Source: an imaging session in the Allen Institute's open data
# Inhibitory neurons in visual cortex surge before impulsive licks, and keep surging after the mouse quits

A mouse at an early stage of training faces a motionless pattern of stripes and waits for it to turn. She waits badly, trying the water spout about every three seconds. Just before most tries, activity surges through the inhibitory neurons in a patch of her primary visual cortex. Nothing has happened on the screen, yet this rise is almost as large as their response to the stripes really turning.

After forty minutes she stops licking, and the surges carry on at nearly the same rate. This hour of recording therefore separates three things that the same inhibitory network carries at once: a recurring surge that accompanies licking but does not need it, a distinct response when the picture changes, and a sustained signal of which pattern is on the screen.

## The cells and the task

Cortical inhibitory neurons come in several families. Parvalbumin cells restrain the cell bodies of excitatory neurons, and somatostatin cells restrain their dendrites. VIP cells mainly inhibit other inhibitory cells. The neurons of layer 1, just under the surface, sit among axons arriving from distant parts of the brain.

In this four-month-old female, all these families could make the calcium indicator jGCaMP8s, so a cell's family can only be guessed. The account covers 478 cells in eight planes, 38 to 302 µm deep, in a column 400 µm wide, imaged 9.5 times a second. Activity is given as a percentage of a cell's baseline fluorescence (ΔF/F), an indirect measure of firing.

A stationary grating stayed on the screen and occasionally turned by 90°, 226 times in all. A lick 0.15 to 1 s after the change (a hit) earned water. A premature lick postponed the next change. For 40 minutes the mouse caught 100 of 105 changes, typically in 0.38 s. In that time she also licked on 7 of 18 sham trials, when nothing changed, and over the hour she made 541 premature bouts of licking. She then quit for nine minutes (1 hit in 51), returned for three and a half (17 in 18) and quit again (1 in 40). The other twelve changes came with free water, five at the start and seven while she was idle; none of those seven drew a prompt lick. She fidgeted on her wheel but hardly ran: sustained forward speed exceeded 1 cm/s for under 2% of the hour.

## 1. Almost every inhibitory cell joins a surge around a premature lick

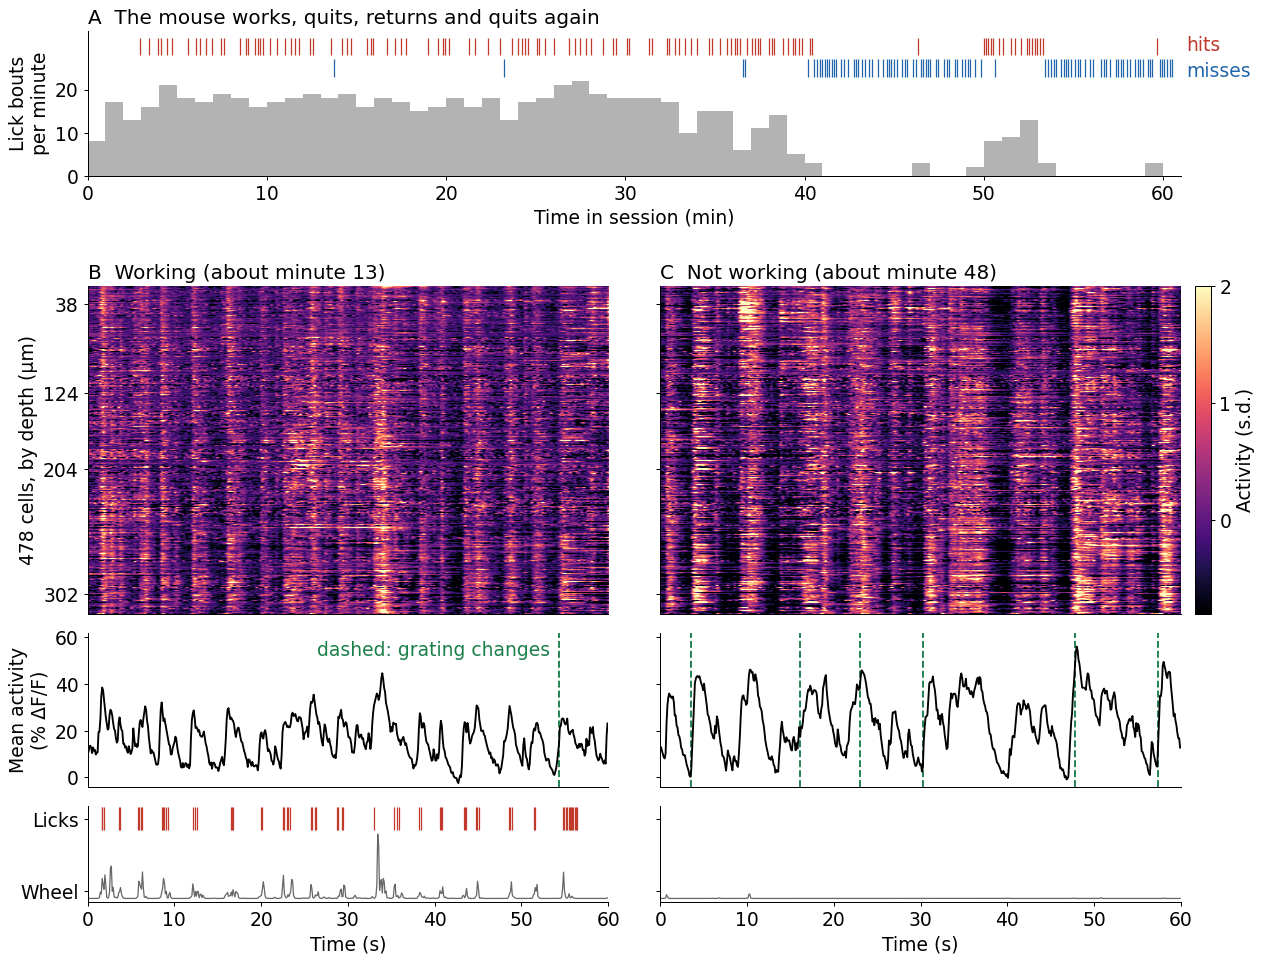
A real change excited 412 of the 478 cells (86%) and suppressed 15, while sham trials moved none. Premature licks recruited even more. Averaged over 411 such licks, well separated from other licks and from changes, 462 cells (97%) rose and only 3 fell. On a single lick about three quarters rose. The population climbed by 14% ΔF/F, against 16% for a real change, although it started from a trough and so peaked at a lower level. Panel B above shows the result: a saw-tooth of activity under an unchanging picture, with a lick on most teeth.

The surge began about 0.35 s before the tongue touched the spout and was half complete 0.16 s before. It gave little warning. Among moments matched for time since the previous lick, the cells distinguished those ending in a lick with 91% accuracy at contact, 73% a tenth of a second earlier, and close to chance 0.4 s earlier. Small movements of the wheel gave equally early notice. The cells thus rise along with the start of the action, and nothing here shows that they decide it.

Movement of the brain under the microscope is an unlikely explanation. It should brighten some cells and dim others, and the surge was about the same size for the quarter of licks with the least wheel movement as for the quarter with the most. Nor is it only stray light from the surrounding mesh of fibres, the neuropil: with that signal subtracted in full, the surge shrank by about two fifths but 379 cells still rose.

The likely cause is a broadcast input. In other mice, axons that release acetylcholine and noradrenaline across the cortex become sharply active at the start of even brief facial twitches (Collins et al., 2023, eLife). Such input could reach inhibitory cells directly, or through excitatory neighbours that were invisible here.

## 2. The surges outlast the licking

If licking made the surges, they should have vanished when the mouse quit. They did not (panel C above, between the dashed lines). Counting rises of at least 8% within half a second, away from any grating change, the network produced 18 a minute while she worked and 16 a minute while she did not. Their typical size was 15% and 18% respectively. They came irregularly, as the steep upswings of a continuous fluctuation, so the count depends on the threshold. Rises of at least 16% came about 10 times a minute in both states.

What disappeared was their link to licking. During work, 67% of surges fell within 0.6 s of the start of a lick bout, against 32% expected by chance, and 80% of premature licks had a surge. While she was idle, the wheel stayed practically still during 79% of surges, although small twitches were twice as common during surges as between them.

These silent surges drew on much the same cells. Cell by cell, their strength resembled that of the lick surge (correlation 0.71) far more than that of the response to a grating change (0.31).

One interpretation is that arousal rises and falls every few seconds, and that motivation determines whether a rise is accompanied by a lick. The impulsiveness of a beginner would then reflect a loose gate on something that is always running. This is a guess. No measure of the face or eyes was available, and a whisker twitch or eye movement could have accompanied every apparently silent surge.

## 3. Layer 1 leads, and vision gains weight with depth

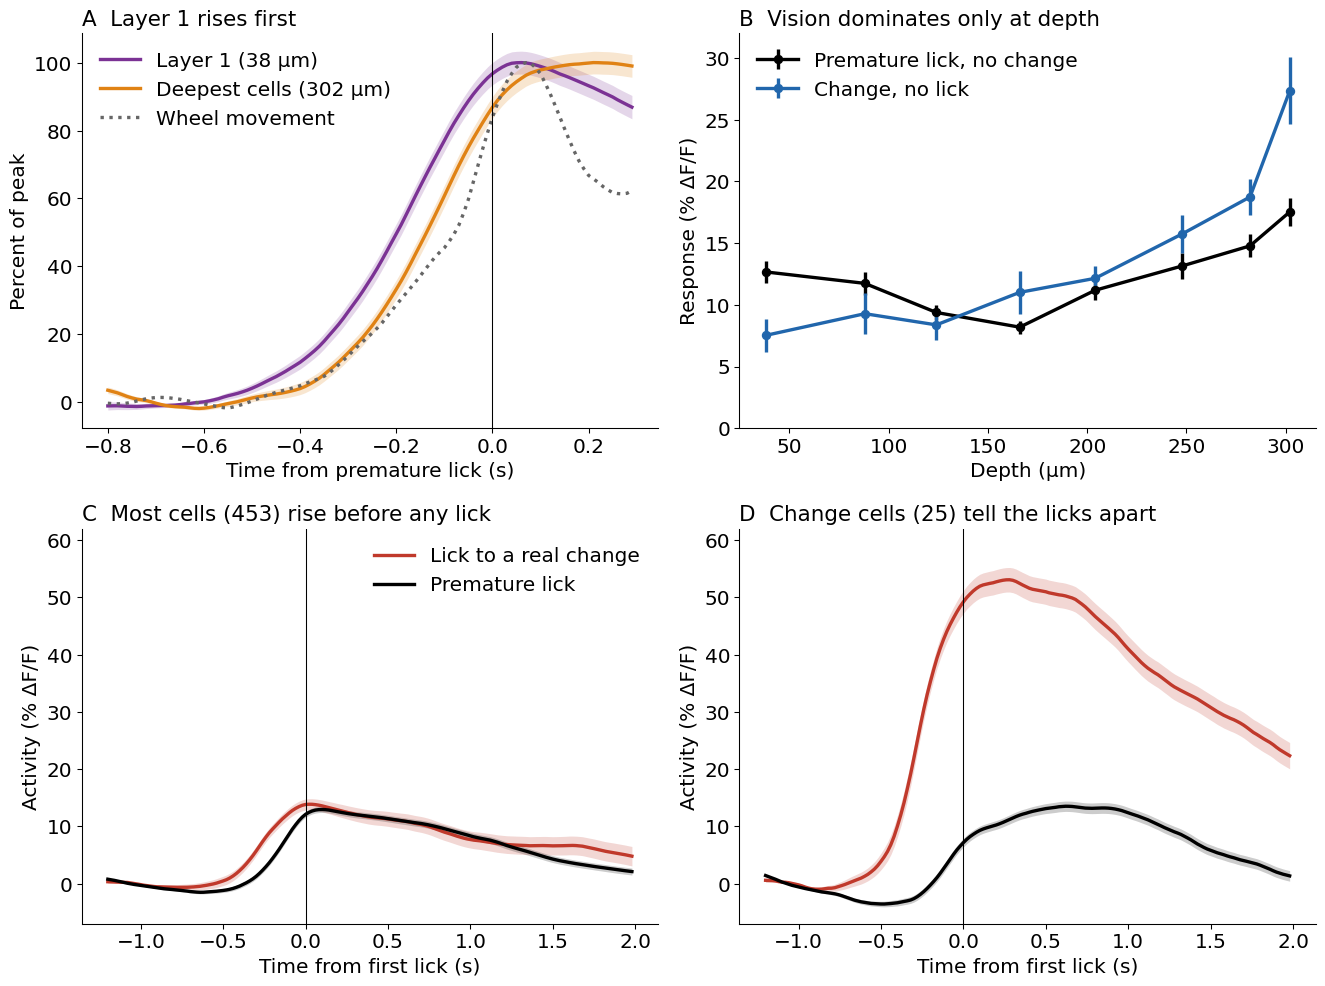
The surge did not reach all cells at once (panel A). Layer 1 cells at 38 µm were halfway to their peak 0.20 s before the lick. Cells at 302 µm, scanned at the same instant, got there 62 ms later (95% interval across cells, about 30 to 85 ms). The planes between had intermediate, unevenly ordered timings, so the pattern is a head start for layer 1 more than a wave travelling steadily downward. The order of individual cells repeated between separate sets of licks (rank correlation 0.75).

The balance of responses also shifted with depth (panel B). Layer 1 responded more to a premature lick than to a change that drew no lick, 13% against 8%. At 302 µm the order was reversed, 18% against 27%.

This fits the known anatomy. Visual input from the thalamus is densest near and below the deepest plane. Layer 1 interneurons, studied in auditory cortex, collect input from many distant areas and give prolonged inhibition to the tips of excitatory dendrites (Abs et al., 2018, Neuron). In visual cortex, inhibitory types with more axon in layer 1 tend to be more active during arousal (Bugeon et al., 2022, Nature).

The lead need not mean a relay from layer 1 to the cells below. Layer 1 cells also reached half of their visual response sooner, at 0.06 s against 0.10 s, so they may have faster calcium signals, though only their lead before licks survived full subtraction of the neuropil. And the neuropil at every depth rose about as early as layer 1 did. The input may arrive everywhere together, with layer 1 cell bodies the quickest to follow it.

## 4. A premature lick is not preceded by a false change signal

Does the mouse lick early because her visual cortex mistakenly reports a change? For most cells the two kinds of lick looked alike (panel C). Just before contact they had risen by 13% on hits and by 10% on premature licks.

A small group behaved differently. While the mouse was idle, 25 cells (5%) responded strongly to changes and at least three times less to silent surges. These "change cells" were scattered through the depths below the topmost plane. They kept their character while she worked: just before contact they had risen by 47% on hits but by only 5% on premature licks (panel D). Their modest response to a premature lick peaked 0.6 s after it, too late to have caused it.

The population as a whole made the same distinction. A readout taught only on the idle period, to separate changes from silent surges, recognised a change before 99 of 107 hits and before just 18 of 411 premature licks, a balanced accuracy of 94%. Twenty random cells gave about 80%, and eighty gave 89%. The 25 change cells alone matched the full population. So, nearly, did all the others without them, which means the information is concentrated in these cells but not confined to them.

Her errors therefore look like guesses more than illusions, at least as seen from this patch of inhibitory cells. The change cells may be somatostatin neurons, which favour high-contrast gratings (Millman et al., 2020, eLife). In keeping with a need for visual drive, their activity fell from 36% to 5% when the grating was removed at the end of the session.

## 5. Ignored changes still reach the network, and start just as strongly

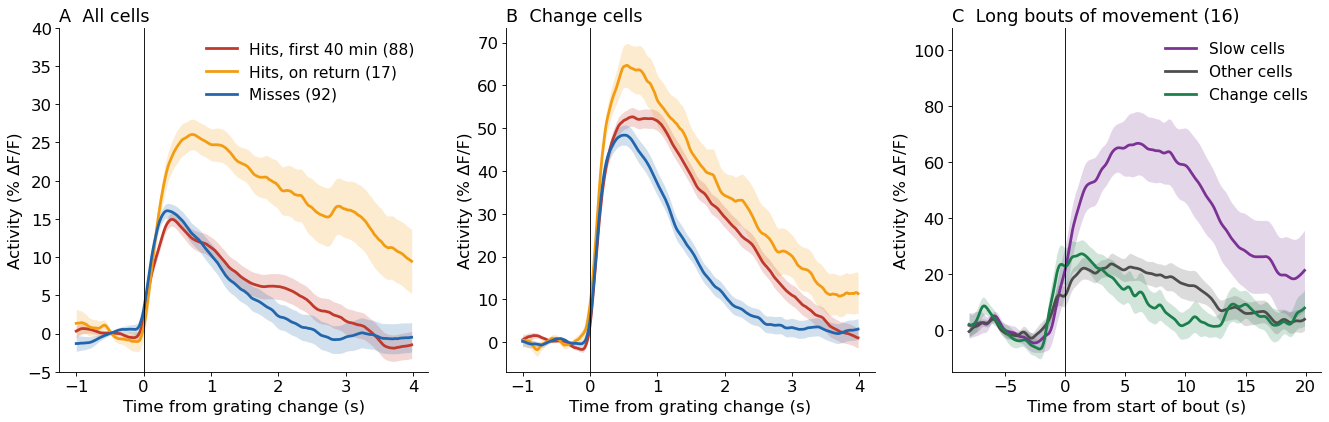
Quitting did not close the visual pathway. From 0.1 to 0.8 s after a change, the population rose by 13.6% on hits and 13.7% on misses. The change cells rose by 46% and 42%, not a reliable difference. In the first 0.2 s the population response was, if anything, slightly larger on misses. Most hits, however, came in the first 40 minutes and nearly all misses afterwards.

Hits and misses parted later. Between 1 and 2.5 s, the change cells held 35% after a hit and 18% after a miss (panel B). Licking, reward and any accompanying eye movements all fall in this interval and cannot be separated.

The brief return to work gives the only comparison matched in time (panel A). Those 17 hits began just like the misses on either side of them, with about 11% in the first quarter of a second. They then went on climbing, to 23% against 16% between 0.1 and 0.8 s, and held 21% in the late interval against 4%. Because misses came both before and after, slow drift of the microscope is an unlikely cause. Hits early in the session showed no such population-wide excess. Nor did the excess need a change or a reward: the surges around 12 premature licks during the return were twice their earlier size.

A plausible account is that the first response is fed forward from the eye whatever the mouse intends, and that arousal is added afterwards. An animal already licking every three seconds may have little arousal left to add, whereas a sated one must rouse herself for each response. The failure on missed trials probably lies downstream of these cells.

## 6. A fifth of the cells swing slowly and strongly with restlessness

A group of 95 cells rose and fell together over long stretches. Their shared activity had a memory of about 11 s, against 1.4 s for the change cells. They responded sluggishly to the grating, taking 0.22 s to reach half their peak where the population took 0.09 s. During 16 long bouts of shuffling on the wheel, their activity averaged 101%, against 36% at other times (panel C shows the rise). Ordinary cells went from 25% to 46%. Wheel movement was not the whole story, since about half of the group's most active moments fell well away from such bouts.

Of the 95, 88 lay between 88 and 248 µm and none in the topmost plane. Their cell bodies were small, 122 µm² in cross-section against 148 µm² for the rest, although other cells at those depths measured only about 135 µm². They were also more active in the brief periods without a grating at both ends of the session. This would fit VIP cells, which are known to follow locomotion and to be suppressed by high contrast (Millman et al., 2020). But the identity is a guess, and the group's borders were blurred: over a third of the other cells also had a memory longer than 5 s.

These cells did not act as a switch for working. On all three occasions when the mouse resumed licking after minutes of silence, their activity was in the top tenth of its idle range, but the same was true of ordinary cells and of wheel movement. Equally large episodes around minute 54 brought no licks at all. The slow cells seem to report general arousal, which may permit a return to the task without being enough to cause it.

## 7. Beneath the surges, the cells keep signalling the pattern for half a minute

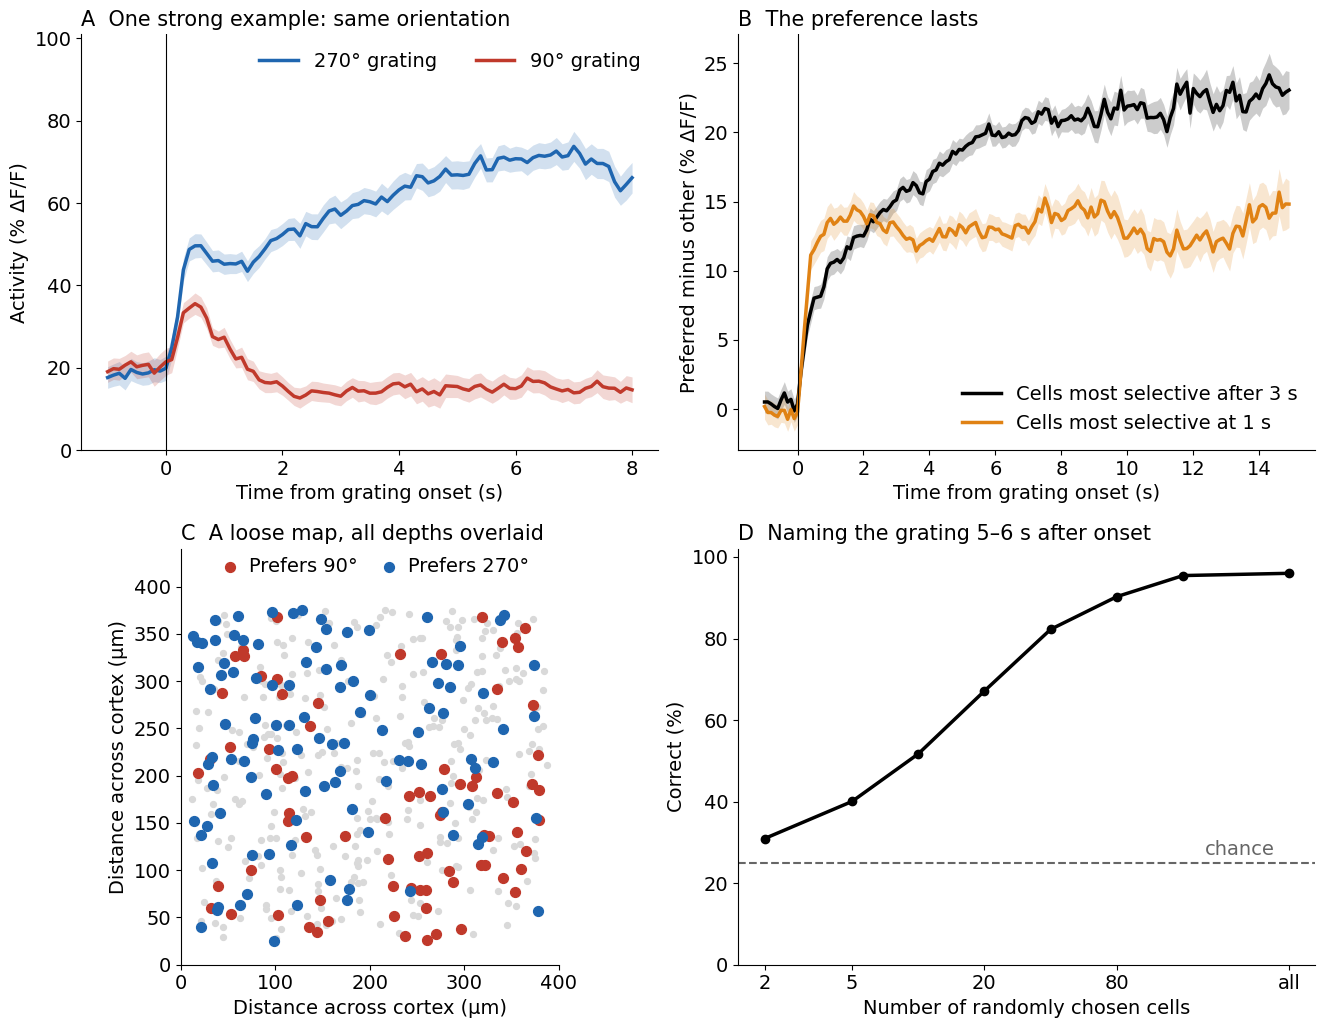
Because premature licks kept postponing the change, a single grating could remain for as long as 74 s. A response to a motionless image might be expected to fade. The shared burst did fade within a few seconds, but a pattern specific to the grating stayed.

There were four gratings, at 0°, 90°, 180° and 270°. Those half a turn apart have the same orientation, and presumably differ only in where the light and dark bars fall. Yet from three seconds onward, 220 cells (46%) distinguished the members of at least one such pair (panel A shows a strong example). The fraction was 66% in the three deepest planes and 34% above them. It survived full subtraction of the neuropil and fell to zero when the sequence of gratings was shifted against the activity.

The preference lasted (panel B, for the 90° and 270° pair, on trials not used to choose the cells). In the cells most selective at one second, it was about 13% ΔF/F then and still 13% at ten to fifteen seconds. In those most selective later, it climbed from 10% to 22%, and it rose after misses too. Much of that climb is probably calcium accumulating: in both sets, the difference in firing inferred from the fluorescence was largest in the first half second, then settled to a plateau at roughly a quarter to a half of that size.

Five seconds after onset, the population identified which of the four gratings was present on 96% of held-out trials, where chance is 25%. Twenty random cells gave 67% and eighty gave 90% (panel D). The same code still worked on 44 of 45 gratings at 20 s and 19 of 20 at 30 s. Learned while the mouse worked, it was 96% correct while she idled.

Preferences formed a loose map (panel C). In one third of the field, 26% of the selective cells preferred 90° to 270°. In the opposite third, about 220 µm away, 67% did. The neuropil showed a gradient in nearly the same direction in the six planes below 100 µm. The map for the other pair was weaker.

The probable mechanism is the cortex's map of visual space. Neighbouring cells look at neighbouring parts of the screen, so an interneuron that pools local input inherits a bias for whichever bar lies there. Inhibitory cells are often described as broadly tuned for orientation, but that need not make them blind to position. This signal also stayed intact through the lick surges, at 20% just before and 22% during them. That argues against the surges being responses to large eye movements, which should have shifted the bars on the retina and disturbed the pattern. Blinks and small eye movements remain possible.

## What this hour suggests

In this one mouse, a rise in average inhibitory activity was a poor guide to what was on the screen, since an impulse brought almost as large a rise as a real event. The visual information lay mainly in the differences between cells, and it persisted whether or not she used it. The clearest thing lost when she gave up was the link between the network's recurring surges and her tongue.

Whether the surges shrink, slow down or merely come uncoupled from licking as a mouse learns to wait cannot be told from a single session. Nor can their effect on excitatory neurons, since some of the cells that surge inhibit other inhibitory cells.

